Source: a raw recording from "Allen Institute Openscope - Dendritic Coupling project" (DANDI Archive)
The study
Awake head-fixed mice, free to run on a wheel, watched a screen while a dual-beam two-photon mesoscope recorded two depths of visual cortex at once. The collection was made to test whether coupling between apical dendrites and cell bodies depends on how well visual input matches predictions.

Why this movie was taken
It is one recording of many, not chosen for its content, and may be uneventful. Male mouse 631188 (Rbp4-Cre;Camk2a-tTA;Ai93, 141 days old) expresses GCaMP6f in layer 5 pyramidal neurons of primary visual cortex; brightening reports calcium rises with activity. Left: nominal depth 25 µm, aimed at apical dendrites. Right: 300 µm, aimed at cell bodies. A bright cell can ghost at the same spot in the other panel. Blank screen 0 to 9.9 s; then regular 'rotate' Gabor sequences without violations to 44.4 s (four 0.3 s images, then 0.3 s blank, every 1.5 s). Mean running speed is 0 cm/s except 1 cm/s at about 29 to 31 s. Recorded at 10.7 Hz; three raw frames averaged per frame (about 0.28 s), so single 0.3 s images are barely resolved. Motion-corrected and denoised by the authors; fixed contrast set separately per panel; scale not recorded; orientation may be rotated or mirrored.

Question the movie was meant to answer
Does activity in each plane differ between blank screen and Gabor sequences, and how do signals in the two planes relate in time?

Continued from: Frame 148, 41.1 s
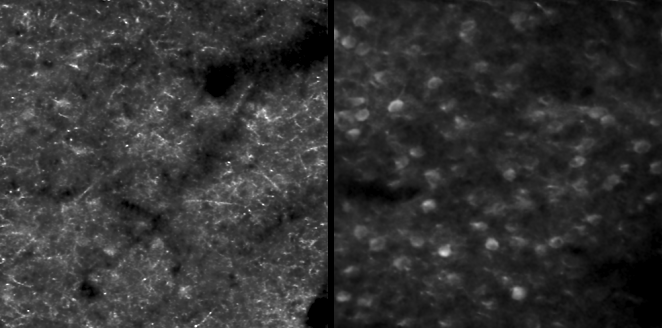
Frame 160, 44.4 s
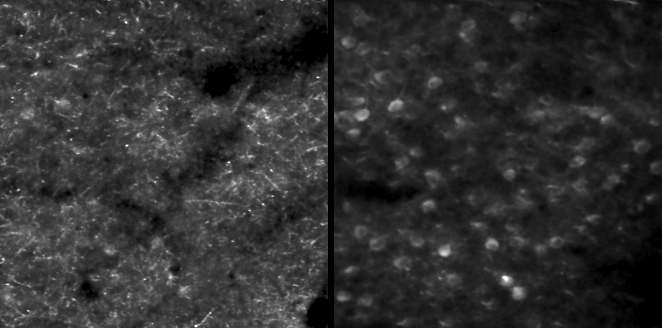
Layer 5 stays sparse to the end of the Gabor run at 44.4 s, with neurons still bursting in turn. The soma beside the deep vessel and its dendritic partners settle to baseline, with no repeat of their event. A deep soma that fired at 4.7 and 8.7 s on the blank screen flares again at 42.5 s, so it does not depend on the Gabors. The edge soma becomes intense by 42.7 s, peaks at 43.0 s across a sequence boundary, then declines; its superficial ghost follows. This is its fourth strong burst, each rising around the end of one sequence or the start of the next. A small two-part structure lights at 42.7 to 43.0 s.

Superficially, a thick segment near the corner flashes at 42.7 s and is fading by 43.3 s, when a deep soma nearly beneath it flares. The segment is elongated and earlier, so it is not that soma's ghost, but the roughly half-second lag is long for direct triggering and no trunk links them. Another short segment lit at 42.2 s probably reports dendritic calcium too.

By 44.4 s the small soma that burst at 33.5 s fires again, also late in the sequence. That fits fourth-image preference without establishing it. These views show no broad change from the blank period.

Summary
Layer 5 pyramidal neurons receive input near their somata and on layer 1 tufts. Dendritic calcium spikes and back-propagating action potentials can link these compartments. Here a few neurons at a time burst, recover as calcium clears, and are replaced by others. Bursts occurred during the blank screen (4.2 s), including a clustered run at 8.7 to 9.8 s, and continued through the Gabors to 44.4 s. A slight, diffuse brightening of both planes followed the first Gabors, peaking near 10.6 s; later onsets and the slight movement at 29 to 31 s brought no broad response. One soma stepped up at 1.7 and again at 8.1 s, stayed raised into the Gabors, and was back at its starting level by about 16 s. Superficial branches lit briefly: a zigzag at 21.5 to 22.1 s, and a straight branch with edge segments near 27 and 40 s, both times with the same deep soma. Many round superficial flashes were probably ghosts.

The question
Partly. No step in event rate marks the first onset in either plane. Events were up to about twice as frequent in mid-recording as on the blank, but fell back toward the blank rate by the end, so the rise is not clearly stimulus-driven. The diffuse rise after 9.9 s may be a modest visual response, since another stationary mouse showed one, but a rise of similar size occurred near 4 s on the blank. Across the population, events were not locked to the 1.5 s sequence, yet individual cells that fired repeatedly tended to keep their own phase, more than random timing predicts (p < 0.01). In time, most dendritic events had no identifiable somatic partner. The best pairing, near 27 and 40 s, rose almost together, with the soma outlasting the dendrites at 27 s. The same soma also fired at 9.2 and 15.4 s with at most a faint dendritic rise, so coupling, if this is one cell, was conditional. A second candidate, a small body and a displaced compact spot, lit together at 12.8 and 25.7 s. Chance coincidence among many sites, sampling and missing trunks leave parentage and direction unresolved.

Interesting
1. The corner soma flared five times, at 10.9, 18.4, 22.9, 29.0 and 39.4 s, always about 1.0 s into a sequence, but in only 5 of 23 sequences. The tapered soma (15.4, 18.4, 33.2, 38.0 s) and a small soma (27.9 to 44.4 s) also fired late. They could prefer the fourth image or its position, responding unreliably; confidence is moderate to low because the cells were picked out afterwards. Aligning all repeats and shuffling image order would test it.

2. The soma beside the deep vessel lit its apparent tuft in two of four bursts, and the stronger 9.2 s burst failed where the weaker 40.5 s one succeeded. Tuft input or spike rate may gate the spread; in other V1 layer 5 recordings about 40% of somatic events faded before the tuft (PMC6974354). The timing is clear, the shared identity less so. Tracing the dendrite to the soma, then silencing layer 1 input, would test it.

3. Some dendrites lit without a matching bright soma, including the zigzag, which relit weakly at 29.0 s, and a thick segment active at 16.5, 23.5 and 28.2 s. Local dendritic spikes are possible, but branch-specific events were rare in that study, so somata outside the field are likelier. Sparse labelling and blocking NMDA receptors in layer 1 would separate these.

